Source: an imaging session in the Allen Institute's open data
# A visual cortex that fast motion turns down, except at one depth

One expects the visual cortex to be quiet in front of a blank screen and busy when something moves. In this mouse, a column of 2,618 neurons was about as active on plain grey as during a strong, slowly drifting grating. The grating mostly changed which cells fired. When the stripes moved fast, the column lost 40–50% of its activity.

One thin band escaped. About 200 µm below the surface sat a concentration of neurons that preferred fast motion and were also the first to answer an ordinary slow grating. The same band led a rhythm of four to six cycles per second that ran through the column when a slow grating ended or a fast one began. Together these observations suggest a circuit with an input stage that accepts fast signals, surrounded by a tonically active network that those signals suppress.

## The circuit and the experiment

Primary visual cortex receives the eye's signals from the thalamus, mainly in layer 4 and the bottom of layer 3. Activity spreads from there to the upper layers and to the output cells of layer 5. Inhibitory neurons are recruited at each step, so a stimulus can lower a cell's firing as well as raise it.

The mouse was a four-month-old male, awake and head-fixed on a disc, with no task. Its neurons, excitatory and inhibitory alike, carried the sensitive calcium indicator jGCaMP8s tethered to ribosomes. This design confines the signal to cell bodies and largely removes the glow of surrounding fibres (Grødem et al., 2023, Nature Communications). A two-photon microscope imaged eight planes, each 400 µm square, at nominal depths from 50 to 400 µm, 9.5 times per second for an hour.

Cell bodies were smallest and most numerous at 250 µm and larger from 300 µm down. That suggests layer 4 lay near 200–250 µm and layer 5 beneath it, shallower than usual. These layer names are guesses from appearance.

Gratings drifted in eight directions for 2 s each, separated by 1 s of grey. Two blocks varied contrast from 5% to 80% at a drift rate of 1 Hz. Two others varied drift rate from 1 to 15 Hz at 80% contrast. Below, "slow" means 1 Hz (25 degrees per second) and "fast" means 8 or 15 Hz (200 or 375 degrees per second). Stripe width never changed, so speed cannot be separated from flicker rate. Thirty blank trials were mixed among the 1,090 gratings, and six minutes of grey divided the session in half. Running and pupil size were not available.

The familiar properties were all present. Ninety percent of neurons distinguished among the directions of slow, strong gratings, and 52% were significantly excited by at least one direction.

## Slow gratings redistribute activity without adding much

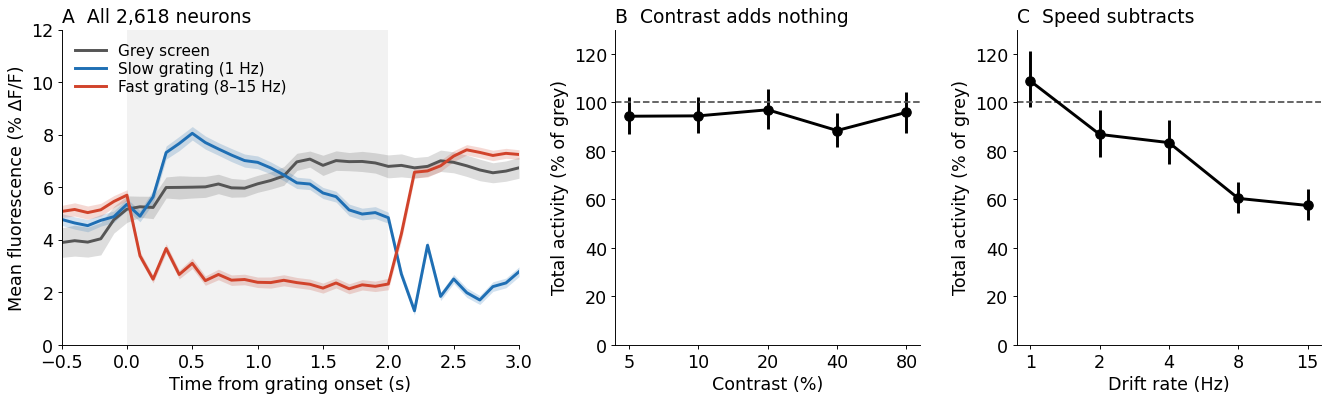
The column's total activity, meaning the summed size of its calcium events during a stimulus, barely depended on contrast. From 5% to 80% contrast it stayed between 88% and 97% of the level on blank trials. In the drift-rate blocks the strong slow grating reached 109%, not reliably different from blank. The six minutes of uninterrupted grey gave an independent reference, and there the neurons were 5% more active than during strong slow gratings.

Gains and losses cancelled across cells. Averaged over directions, strong slow gratings raised the activity of 29% of neurons and lowered that of 24%. They cancelled across depth, with activity rising to 127% of the grey level at 100 µm and falling to 76% at 250 µm. They also cancelled over time: mean fluorescence rose above the grey level for about the first second, then sank below it (panel A). When the grating vanished, activity fell further, and 44% of neurons dropped significantly below their grey level. The one-second gap between gratings was therefore often a trough, against which the next grating would look more excitatory than it was.

A plausible mechanism is normalization, in which driven cells recruit inhibition that takes activity away from the rest. The balance was not absolute, however. During one episode of 160 s, the population shifted into a different state, and gratings of 20–80% contrast drove it to 124–129% of the usual grey level. A bout of running or arousal is a possible cause, but could not be confirmed.

## Fast gratings suppress almost half the neurons

Total activity fell steadily with drift rate, to 87% of the grey level at 2 Hz, 83% at 4 Hz, 60% at 8 Hz and 57% at 15 Hz (panel C above). These values run a little high, because most of these blanks came late, when the signal had faded. Against blanks from the same block, fast gratings left 53%.

Fast gratings significantly suppressed 46% of neurons and excited 14%, averaged over directions. Shuffled trials produced such effects in fewer than 1%. The suppression was largely indifferent to direction: 84% of suppressed cells fell below their grey level for all eight.

It was also quick and dependable. Fluorescence was halfway down about 0.1 s after the grating appeared and halfway back about 0.13 s after it left. The population fell below its average grey level on 94% of fast trials.

That speed argues against dimming by dilating blood vessels. Background fluorescence does not explain the effect either, since 40% of cells remained suppressed when all of the surrounding signal was subtracted. Slow changes in arousal or focus are unlikely causes, because the speeds were interleaved. In each of eight successive stretches, fast gratings evoked only 44–65% as much activity as slow ones.

Fast motion is thus an active signal here, and more than a stimulus too quick to see. One possibility is that it drives fast-spiking inhibitory neurons, while excitation, passing through synapses that weaken with rapid use, fails to keep up. Another is that it removes a steady drive supplied by the thalamus on grey. Uniform light is known to sustain thalamic input to this cortex that oscillates near 60 Hz, and contrast suppresses that oscillation (Saleem et al., 2017, Neuron). Calcium in cell bodies cannot separate added inhibition from withdrawn excitation.

## A band at 200 µm takes the fast signal and answers first

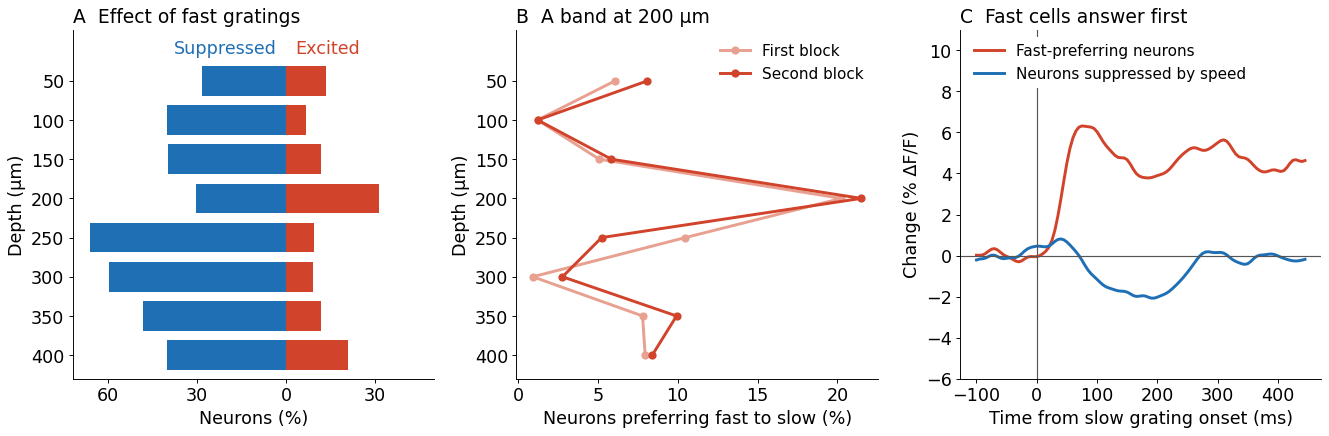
The suppression had a sharp profile in depth. Against blanks from the same block, fast gratings left 37% of the activity at 100 µm, 34% at 250 µm, 47% at 300 µm and 71% at 350–400 µm. Only the 200 µm plane held its level, at 107%. There, 31% of neurons were excited and 30% suppressed. In the next plane down, only 40–50 µm away, 9% were excited and 66% suppressed.

In all, 175 neurons were excited by fast gratings and preferred them to slow ones. About half lay at 200 µm, where they made up 21% of the cells, against 1% at 100 µm, 2% at 300 µm and 6–8% at 150, 250 and 400 µm. The peak appeared at the same depth in two blocks recorded half an hour apart (panel B, which also counts cells that fast gratings merely suppressed less). Imperfect separation of the simultaneously imaged 200 and 250 µm planes is an unlikely cause, since these neurons were at least as common where no recorded cell lay beneath them.

These cells were quick in other ways. On separate trials with slow gratings, 42% of them responded within the first 100 ms, compared with 5% of all other neurons. Their mean signal peaked about 75 ms after onset. The neurons suppressed by speed were just then starting a dip that bottomed out near 190 ms (panel C). Of the fast-preferring cells, 44% followed the individual cycles of an 8 Hz grating, against 11% of the whole population. They were also quiet on grey, with about one fifth the activity of the suppressed cells.

Could they simply be fast-spiking interneurons? Such cells are usually active at rest and broadly tuned. These were sharply tuned: 83% responded less than half as much to the orthogonal orientation as to their preferred one. The better guess is that most are excitatory cells receiving direct thalamic input, near the border of layers 3 and 4. One observation complicates this reading. The plane at 250 µm, which looked most like layer 4, was the most widely suppressed. If both planes lie in the input zone, that zone contains two functionally distinct tiers.

## The column rings at certain transitions

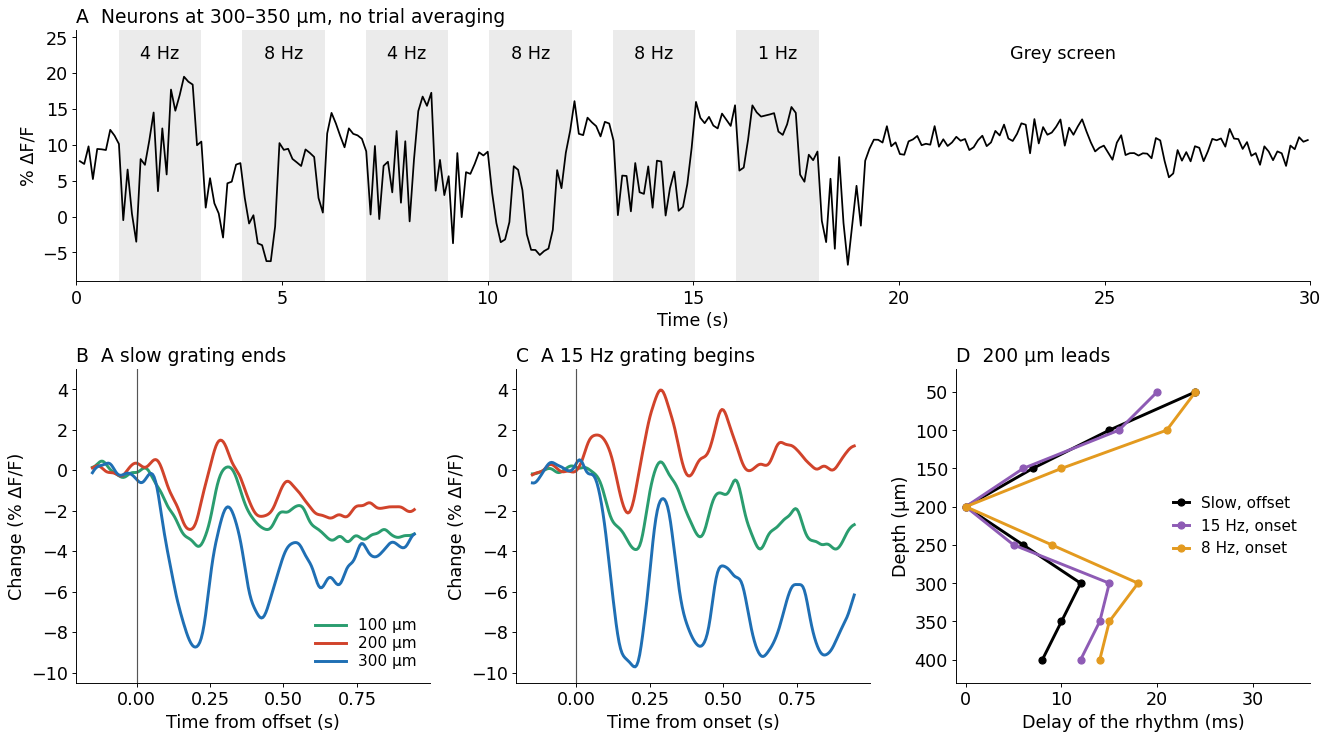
On steady grey, the summed activity of the deeper neurons was high and mostly smooth. Gratings broke it into deep, repeated dips, visible without any trial averaging (panel A).

After a strong slow grating ended, activity fell to a trough at about 195 ms, rebounded at 300 ms, fell again at 430 ms and rebounded at 535 ms. This is a damped oscillation at 4.2 Hz (95% interval 4.1–4.3 Hz), whose average faded with a time constant of about 0.26 s. The screen was uniform by then, so the rhythm came from within the visual system. Two thirds of all neurons took part significantly, from 39% at 50 µm to 84% at 350 µm, and almost none oscillated in the opposite phase. The background rang too, and subtracting all of it left 42% of neurons participating.

Fast gratings reversed the pattern. The column rang when they began and recovered smoothly when they ended. Rapid fluctuations large enough to occur only 1% of the time on grey followed 38% of slow-grating offsets, 3% of fast-grating offsets and none of the blanks. The effect grew with contrast, from 1% of offsets at the lowest contrast to 44% at the highest. What the two strongest triggers share is an abrupt drop in population activity. A transition was not required, however: such fluctuations also broke out during the second half of 17% of strong slow gratings.

The rhythm was not a fixed clock. It ran at 4.5 Hz after the onset of a 15 Hz grating but at 5.8 Hz after the onset of an 8 Hz grating, and both values repeated across blocks. It was much weaker during the 160 s episode described above. Nor did it account for the suppression: fast trials without large fluctuations lost as much activity as the others (60% of the grey level, against 58%).

Brain movement is an unlikely source. A shift in focus brightens some cells and dims others, yet cells that brightened and cells that dimmed as the focus slowly drifted, by 10–13 µm over the hour, rang with the same sign.

Electrical recordings in awake mice have revealed a similar 3–5 Hz rhythm that reduces visual responsiveness (Einstein et al., 2017, Journal of Neuroscience). Familiar stimuli evoke one near 5 Hz (Gao et al., 2021, Journal of Neuroscience). It has been tied to the loop between thalamus and cortex (Nestvogel and McCormick, 2022, Neuron), although its origin is debated. A reasonable guess here is that a sudden loss of drive hyperpolarizes thalamic cells, which fire rebound bursts and restart the cycle. The rhythm was already strong in the first minutes, but the mouse's earlier experience of gratings is unknown.

## The rhythm appears first in the fast band

Because stimuli fell at different moments between imaging frames, averaging across trials resolves timing much more finely than a single frame. For all three triggers, the oscillation came earliest at 200 µm (panel D above). It followed 6–10 ms later at 150 µm, 15–21 ms later at 100 µm and 20–24 ms later at 50 µm. Going down, the delay was 5–9 ms at 250 µm and 12–18 ms at 300 µm, shrinking slightly to 8–14 ms at 400 µm. Each delay was uncertain by about 1–4 ms.

The earliest plane was not the one with the largest swings. Those were at 300–350 µm, where the oscillation was about one and a half times as large. This order would be expected if each cycle entered through thalamic synapses near 200 µm and then recruited the large, tonically active cells below.

Two cautions apply. These are delays in calcium, which may rise at different rates in different cell types. The microscope also visited pairs of planes in a sequence symmetric about the middle, so an unnoticed timing error could mimic part of the V shape. It could not create the lead of 200 over 250 µm, or of 400 over 50 µm, since each of those pairs was imaged simultaneously.

## Contrast changes who fires, and how soon

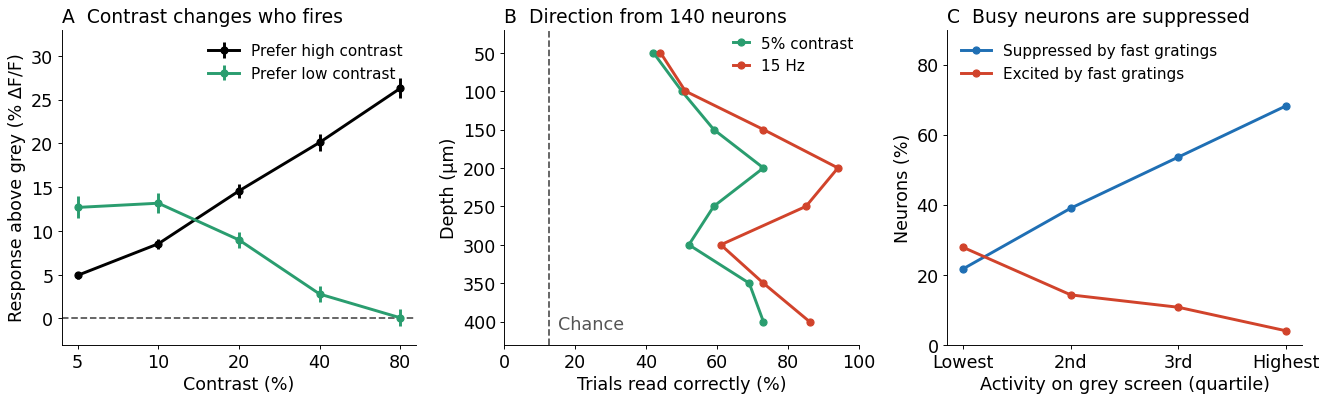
The flat total across contrasts concealed an exchange between two groups. In a given block, about 25% of neurons preferred high contrast and 7–9% low contrast, although shuffled contrasts put 5% in the latter group. On average, cells chosen in one block kept their preference in the other (panel A). The low-contrast group raised its fluorescence by about 13% at contrasts of 5–10%, and by essentially nothing at 80% in the same direction.

Ninety-two neurons qualified as low-contrast cells in both blocks, where chance would give 17. Of these, 39 favoured the same one of the eight directions. This resembles the findings of Millman et al. (2020, eLife). In that study, VIP interneurons responded to faint front-to-back motion, whereas somatostatin interneurons responded at high contrast. Growing somatostatin inhibition could therefore be what shuts off the low-contrast cells. But that study found low-contrast excitatory cells mainly in layer 2/3, and here low-contrast cells occurred at every depth, at 1–5% of each plane by the stricter count.

Contrast also set the pace. Driven cells reached half their peak response after 0.44 s at 5% contrast and after 0.16 s at 80%.

Direction remained legible throughout. A linear readout of the population, trained on one half of the session, named the direction on the other half on 89% of trials at 5% contrast, where chance is 12.5%. It reached 97% at 15 Hz, despite the suppression. With only 140 neurons, the 200 µm plane scored 94% at 15 Hz and the 100 µm plane 51% (panel B). A readout trained at 80% contrast still scored 89% at 5%. The leading cells changed with contrast, but enough neurons kept their preferences to support a common code.

## Activity on grey is sparse and only faintly echoes tuning

During the six minutes of grey, the median neuron produced 2.7 large calcium transients per minute. A typical one raised fluorescence by 50% and lasted about a third of a second at half height. A tenth of the cells produced none, and another tenth produced more than 11 per minute. Smaller events escape this count.

In a two-second blank trial, the most active 5% of cells supplied 39% of all activity. Strong slow gratings raised that share only to 43–44%, and fast gratings raised it to 55%. Sparseness was thus mostly a standing property of the network, which fast motion sharpened by removing the background.

A neuron's activity on grey said nothing about how much its best slow grating added (rank correlation 0.01). It did predict suppression. Fast gratings suppressed 68% of the busiest quarter of cells and 22% of the quietest (panel C above), and slow gratings did the same more weakly (34% and 12%). Part of this is inevitable, since a silent cell cannot show suppression. But excitation by fast gratings ran the other way, reaching 4% of the busiest cells and 28% of the quietest.

Pairs of neurons were weakly correlated on grey, at 0.03 on average. Similarly tuned pairs reached 0.04 and oppositely tuned pairs 0.02, a small difference that exceeded shuffles. The pattern of correlations on grey resembled the pattern of shared trial-to-trial fluctuations during gratings (correlation 0.33) far more than it resembled similarity of direction tuning (0.06). Ongoing activity probably reflects common inputs that persist during vision, with a smaller contribution from connections between like-tuned cells.

## What this column suggests

This is one location in one mouse, with cell types unidentified and behaviour unmeasured. Within those limits, grey appears to be an active operating state. Slow patterns reallocate its activity, fast patterns remove much of it, and sudden drops set the column ringing. The narrow band that prefers speed, responds first and leads the rhythm is the natural candidate for the point of entry. Recording thalamic axons and identified inhibitory cells at that depth would test the idea.

